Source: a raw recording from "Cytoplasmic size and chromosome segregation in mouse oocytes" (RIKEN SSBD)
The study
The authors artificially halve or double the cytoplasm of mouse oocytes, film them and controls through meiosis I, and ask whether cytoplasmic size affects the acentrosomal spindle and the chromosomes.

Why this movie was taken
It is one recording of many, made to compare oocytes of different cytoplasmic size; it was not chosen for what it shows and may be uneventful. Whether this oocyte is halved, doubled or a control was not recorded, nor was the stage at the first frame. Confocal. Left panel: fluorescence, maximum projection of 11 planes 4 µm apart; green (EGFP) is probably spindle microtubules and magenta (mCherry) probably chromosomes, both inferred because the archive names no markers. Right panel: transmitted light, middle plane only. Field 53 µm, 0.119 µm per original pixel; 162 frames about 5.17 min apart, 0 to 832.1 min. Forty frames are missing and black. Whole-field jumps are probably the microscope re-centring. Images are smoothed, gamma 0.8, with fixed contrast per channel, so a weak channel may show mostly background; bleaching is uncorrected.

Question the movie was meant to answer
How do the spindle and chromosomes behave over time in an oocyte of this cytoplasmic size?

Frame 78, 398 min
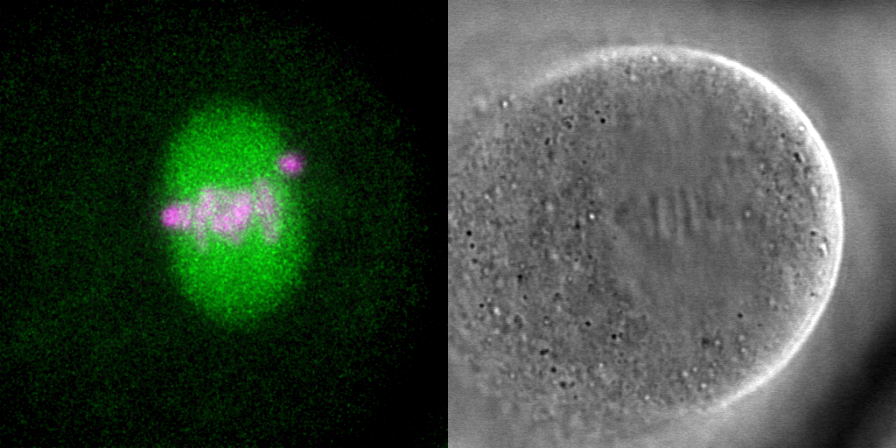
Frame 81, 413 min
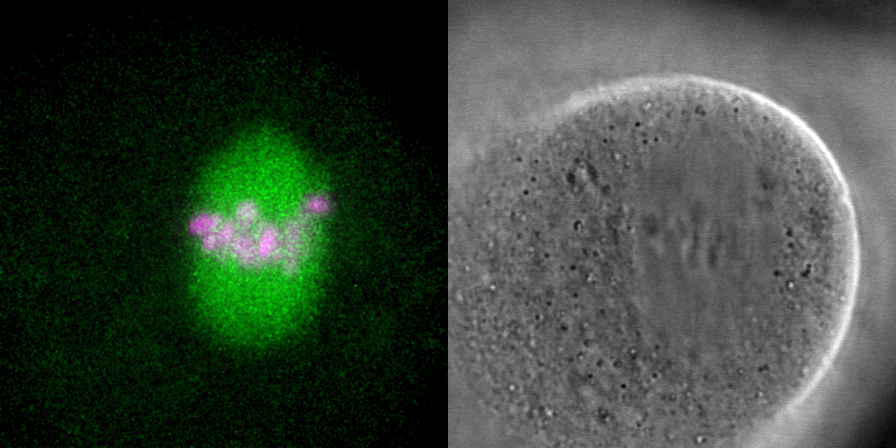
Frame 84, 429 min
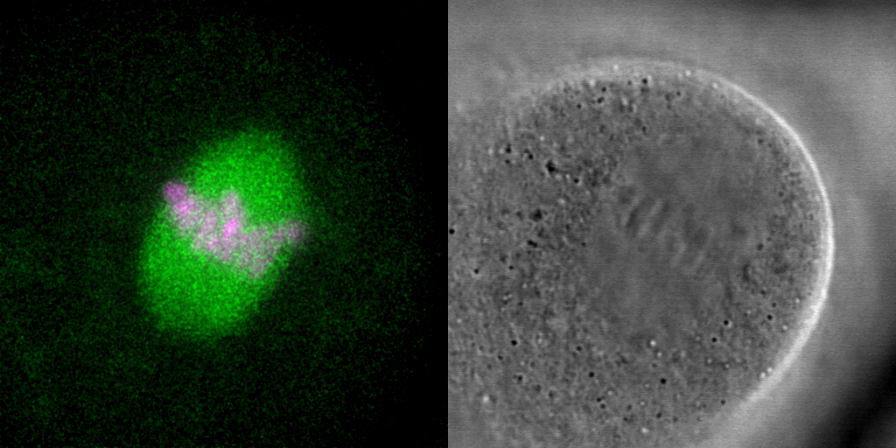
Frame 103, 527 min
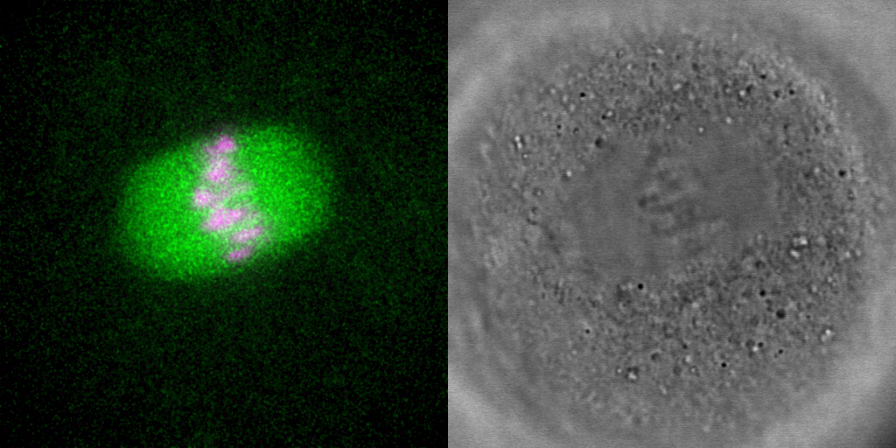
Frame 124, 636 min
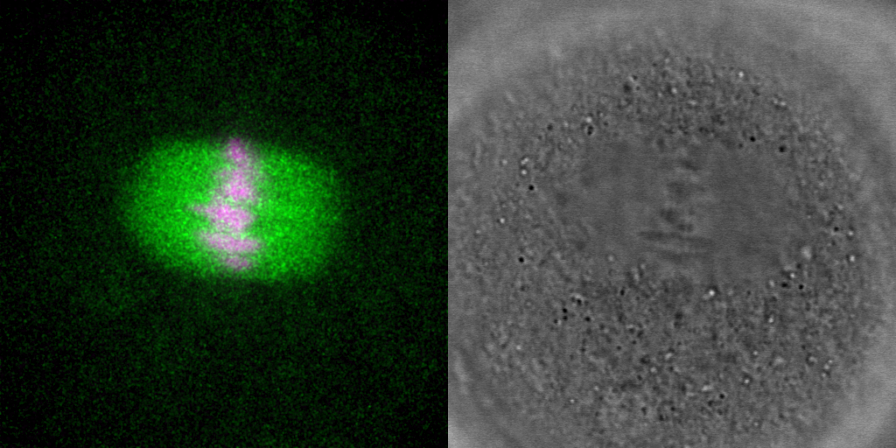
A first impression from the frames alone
The metaphase spindle makes a net half-turn in one direction. The notes describe separate swings, but the contact sheets show they mostly add up. The spindle axis is roughly vertical at 398 min, near horizontal by about 543 min, oblique again at 708-739 min and vertical at 806 min. The round body on one flank appears to travel a quarter turn by 543 min and to the opposite side by about 739-806 min. This suggests a net clockwise turn of about 180 degrees in 7 h, with pauses and small reversals, after a weak drift the other way before about 305 min. Random pivoting would be expected to reverse more often, so persistent cytoplasmic flow, cortical actin torque or slow rolling of the whole oocyte are candidates. Plate and rods follow throughout. One cell cannot establish handedness.

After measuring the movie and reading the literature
Egg-cell spindle slowly turns half a circle
In one mouse egg cell that had not divided by the end of a 14-hour film, the chromosome-separating spindle slowly turned about 200 degrees clockwise over seven hours, but the film cannot show whether the spindle turned inside the cell or the whole cell rolled.

The test that would settle this could not be made: granules in this movie lose all correlation within five minutes, so whether the cytoplasm turned with the spindle is unknown, although the method works on a synthetic rotation and on sister movies L18 and L4. What follows is a confirmed movement in one oocyte with an undecided cause.

The first reader was right that the swings add up. Fitting the spindle axis in 70 usable frames gives +5° at 398 min and -196° at 832 min, a net clockwise turn of about 200°. The axis never moves more than 17° between frames, and the projected spindle keeps its size, so neither lost count nor the maximum projection can have produced it; depth motion is hidden, however. The flank chromosome moves left to top to right until it becomes unidentifiable near 801 min. The motion comes in two bouts separated by about two hours of standstill, after a 46° drift the other way.

Whether it is directed is weak. Counted from bipolarity the net turn has p = 0.02-0.15. From the turning point at 289 min, chosen with hindsight, eight of eight hourly steps have one sign (p = 0.007).

Did spindle or oocyte turn? Until frame 100 the spindle sits 1-5 µm from the projected cell centre and this offset does not follow the axis (slope -0.26); the nearest edge stays right to upper right while the axis turns about 100°. That speaks against a simple roll about the viewing axis, but the offset is small and noisy, and later the cell outgrows the field. Against an internal turn, the cell edge defocuses just as the first bout begins, so something also moved in z.

Sister oocytes are mixed. In L44 axis and spindle position around the cell turned together, slope 0.95, about +150°, the opposite way. In L18 the axis made no net turn (frames 25-135), while the vacuole's bearing drifted 39° (frames 40-135), though it did not follow the axis frame by frame (r = 0.21); L18's fast wobbles were not shared by its cytoplasm. L4 is not testable. So 2 of 4 oocytes turned by more than 150°, without common direction.

The available record does not mention turning; the paper was not accessible. The nearest paper opened, PMC8077531, states that the mouse meiosis I spindle does not rotate during metaphase; rotation in PMC8448345 is an anaphase II event. If the spindle turned inside the cell, this oocyte is an exception to that statement; if the oocyte rolled, it is ordinary. I give roll about 50%, internal turning about 30%, undriven wandering most of the rest. A landmark fixed in the cytoplasm, or z-stacks with full outline, would decide.

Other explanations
1. Spindle turning inside a stationary cytoplasm (actin, streaming or motors): about 30%. For: before frame 100 the off-centre direction does not turn with the axis; in L18 axis wobbles of 6-13° occur while the best-fit cytoplasm rotation is 0 to ±4°, though the vacuole may dominate that fit. Against: no flow was measured; the z shift at onset; no matching net turn in L18; L44's turn is coupled to position in the cell. Mechanism wholly untested.
2. Plain rotational random walk correlated over tens of minutes, no drive: about 18% as a full account; as a mode of motion it could also hold within either of the others. For: opposite earlier drift, 115-min pause, window-dependent significance, opposite direction in L44. Against: 8 of 8 hourly steps of one sign from frame 57.
3. Measurement or 180° ambiguity artefact: under 2%. Small steps, constant projected size, landmark agrees.
4. Fixed handedness: not supported; the 2 oocytes with large turns go opposite ways.

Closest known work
Nearest: PMC8077531 (opened). Same system, mouse meiosis I. It states that the spindle "does not undergo oscillatory movements or rotation during metaphase" and migrates straight to the cortex. What is left as new: one oocyte whose metaphase axis turned about 200° in the image frame. It contradicts that statement only if cell roll is excluded, which it is not; this oocyte may also have been manipulated.
PMC8448345 (opened): spindle rotation in mouse oocytes, but in activated eggs at anaphase II, over tens of minutes, tied to the cortex; with RhoA inhibited the spindle starts a directional "spinning movement around the oocyte".
PMC6959240 (opened): FMN2-actin pushing in meiosis I; the model includes spindle rotation angle and torque. The passages read discuss random versus persistent translation, not a measured long turn.
PMC7125192 (opened): measures spindle against oocyte centroid to tell oocyte movement from spindle movement, so oocyte motion is a recognised confound.
PMC4725770 (opened): zygote spindle centring; the search for rotation showed no measured spindle turning.
PMC7124937 (cited in PMC8448345): not available.

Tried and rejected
Global granule registration in the main movie: flat correlation (about 0.11 at all angles, 62 pairs), though the method recovered a synthetic 12° turn and gave clear peaks near 0 in L18 and L4. Local block matching: only 8-9% of blocks above the 95% null level. Granules reshuffle or leave the plane between frames, so co-rotation is not testable that way; this is not evidence of absence.
Background-haze direction as cell landmark: amplitude falls to 0.05-0.09 in frames 96-120, so its path there is ambiguous. A clockwise path of the haze, as a rolling cell would give, is not excluded.
First vacuole tracker returned no output; replaced in a check, where one late fit (frame 158, 27 µm) is an outlier and the frame-by-frame correlation with the axis is low (0.21); only the slow drift is used.
L44 after frame 97 and L4 after frame 86 (anaphase or later, mask spans other objects) and L4 before frame 55 (near-round spindle) excluded. L44's own net turn is not significant as directed motion (p = 0.12-0.34).
A second chromatin mass with its own nucleolus-like ring is present at 0-57 min; none is visible beside the spindle later. The oocyte may be unusual.

